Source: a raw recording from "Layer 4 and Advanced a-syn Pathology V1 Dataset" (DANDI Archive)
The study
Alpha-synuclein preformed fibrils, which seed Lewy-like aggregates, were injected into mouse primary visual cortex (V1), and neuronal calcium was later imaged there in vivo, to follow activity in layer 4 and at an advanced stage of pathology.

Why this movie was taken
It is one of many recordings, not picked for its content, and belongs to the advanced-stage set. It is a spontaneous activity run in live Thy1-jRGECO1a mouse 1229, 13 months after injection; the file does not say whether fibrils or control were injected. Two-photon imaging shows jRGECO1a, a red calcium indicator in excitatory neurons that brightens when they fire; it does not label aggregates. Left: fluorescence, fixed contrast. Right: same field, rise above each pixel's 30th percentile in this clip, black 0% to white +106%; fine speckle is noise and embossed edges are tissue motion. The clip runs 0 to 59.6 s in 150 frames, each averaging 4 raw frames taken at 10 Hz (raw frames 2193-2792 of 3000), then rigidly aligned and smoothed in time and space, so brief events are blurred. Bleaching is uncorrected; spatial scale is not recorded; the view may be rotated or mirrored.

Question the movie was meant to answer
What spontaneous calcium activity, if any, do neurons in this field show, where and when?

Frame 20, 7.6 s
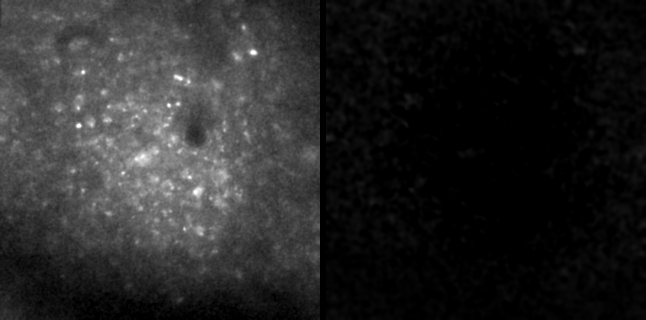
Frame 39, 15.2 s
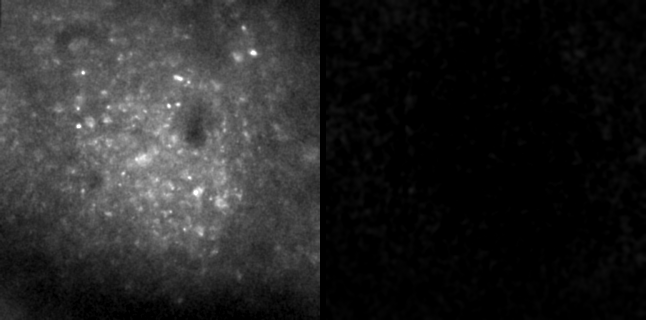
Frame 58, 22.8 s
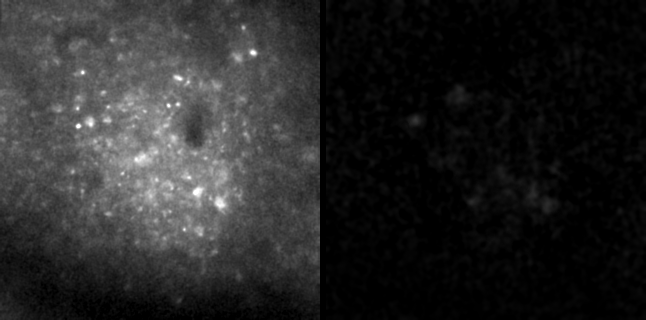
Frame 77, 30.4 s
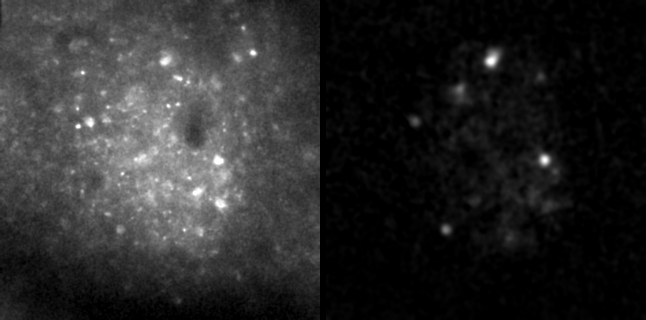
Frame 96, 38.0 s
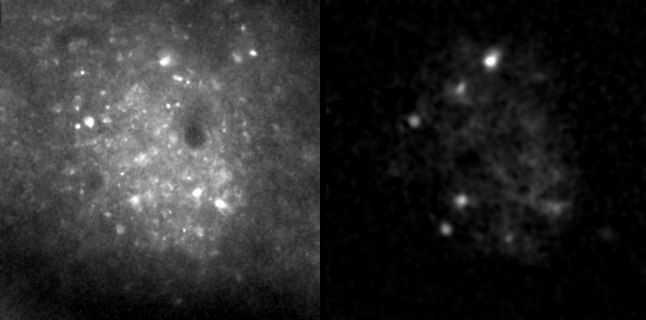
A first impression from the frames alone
Neurons switch on one by one and almost none switch off: calcium plateaus lasting up to tens of seconds. Seen: the first soma brightens from about 6 s. The upper-left cell is strong by 28.8 s, the lower-left cells by about 30 and 37 s, the tapering cell by 47.6 s and its neighbour by 56.0 s. All are still raised at 59.6 s. Known: jRGECO1a dims within about a second or so once firing stops. Inference: each plateau needs continuous firing, failed calcium extrusion, store release, or an indicator response to cell stress. Unlike ordinary sparse spontaneous firing, the number of raised cells only grows. The clip starts about 219 s into the raw run (frame 2193 at 10 Hz), so an imaging-induced cause would have to appear late. The treatment is unknown, so this cannot be tied to alpha-synuclein.

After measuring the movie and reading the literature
Neurons light up in sequence and stay lit
In one minute of imaging one aged mouse's visual cortex, 18 of 19 detected spots, most of them cell-sized, brightened at different times and were still bright when the clip ended, while a patch of tissue around them glowed steadily more; this looks like cells loaded with calcium rather than normal firing, and whether the imaging laser or disease caused it is untested.

Cortical neurons at rest normally give brief calcium flashes. In this clip they switch on at different times and stay on. A detector finds 19 sites, and 18 are still raised when the clip ends, 15 of them for at least 8 s. The cells named by the first reader are there at about the stated times, starting near 6 s. One cell flashes at 30 s and fades. Artificial steps added to the movies show that the detector can see both ONs and OFFs: 20 of 20 ON and 19 of 20 OFF here, and 19-20 of 20 in every other movie. At a looser threshold 24 of 28 sites hold and two go off after being high early.

Two cells rise in under 3 s and hold 28-31 s; others rise over 3-22 s. Some flat tops are display clipping, others are not. The raw data were averaged four frames at a time and smoothed. That could merge fast spikes into a plateau, but could not create steps lasting tens of seconds. The excerpt is 60 s of a 300 s run, so it could hide the endings.

The first reader missed that neuropil in a central patch also climbs, by about 40% at its core, while tissue beyond about 135 px does not. It climbs as much far from lit cells as near them. The patch brightens in place; cells do not join outward or neighbour by neighbour, which argues against a moving seizure front.

The pattern is absent in five other movies, two from this mouse. They show other fields, so it is one episode in one field.

The cause is untested. I favour imaging-triggered calcium loading at about 45%: the patch lies 20-27 px from the scan centre, and repeated scanning is known to raise fluorescence locally in living cortex (PMC4208781). But local baseline brightness does not predict the rise once radius is allowed for, onset does not follow brightness, and four sites lie outside the patch. A focal seizure-like state from the tissue is close behind at about 35%. Ordinary firing is unlikely, since the published half-decay of this indicator is below 0.2 s (PMC6181368).

No source paper was found, and nothing ties the event to alpha-synuclein. The practical message is a quality flag on this run. The other 240 s of raw data would show when it starts and ends; a repeat at lower power would separate laser from tissue.

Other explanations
1. Focal seizure-like or depolarised state from old or diseased tissue, about 35%. For: sustained recruitment plus neuropil rise, as in published seizures (PMC10809036, PMC11913739); a focal patch need not follow laser dose. Against: recruitment scattered over about 37-50 s, no moving front, neighbours not close in time (Mantel r -0.15, p=0.96). Untested: no EEG.
2. Cell-by-cell calcium overload from alpha-synuclein, about 8%. For: study mouse. Against: treatment unknown, 0 of 5 other clips, neuropil far from lit cells rises as much; PFF mice had unaltered transient kinetics (PMC8643497).
3. Ordinary dense firing or arousal, about 4%. Against: half-decay of this indicator in Thy1 mice is 0.11-0.18 s (PMC6181368), so plateaus need continued drive; tissue outside the patch is flat. The off-cell's 3.6 s decay here is slower than that, so its own calcium, or the smoothing, was slow.
4. Focus drift, autofluorescence build-up or display, about 8%. For: slow texture loss, clipping, smooth neuropil rise that autofluorescence could partly explain. Against: asynchronous steps and unclipped plateaus.
Spreading depolarisation is counted in rival 1: the profile scales up roughly in place.

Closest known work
Nearest: PMC4208781 (opened): repeated multiphoton scanning of living mouse cortex gives a gradual fluorescence rise limited to the scanned area, a photodamage marker. Same: gradual local rise. Differs: endogenous fluorescence, no cell-by-cell steps. Left as new: asynchronous, lasting calcium steps in 18 of 19 sites with a neuropil rise, in one clip.
PMC7028383 (opened): heat damage of scanned cortex by histology; no live calcium.
PMC6329792 (opened): high pulse energy alters responses without visible damage; responses fall, no plateaus.
PMC9699699 (opened): ultralong calcium signals in cultured GCaMP6m neurons, possibly apoptotic; different indicator, culture.
PMC10809036, PMC11913739 (opened): sustained calcium in drug-induced seizures; wavefront recruitment.
PMC8643497 (opened): PFF-seeded mice, larger transients, unaltered kinetics.
PMC6181368 (opened): indicator kinetics and lysosomal accumulation, which fits the static specks.
PMC8177884 (opened): says tissue heating is higher above 1000 nm.

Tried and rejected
- Detector at 0.08 gave 234 mostly noise candidates; stricter one used.
- Claim that the rise follows baseline brightness (local laser dose): dropped; partial rho 0.07.
- Neuropil rise as halo from lit cells: rejected.
- Outward order or neighbour-to-neighbour recruitment: not supported.
- Focus drift as the main cause: rejected, though slow texture loss remains.
- Clipping: real in some cells, not the cause.
- Matching fields to the other runs: no match in four orientations.
- Swelling: bright area did not grow in C (77 to 72 px) or D (57 to 56 px).

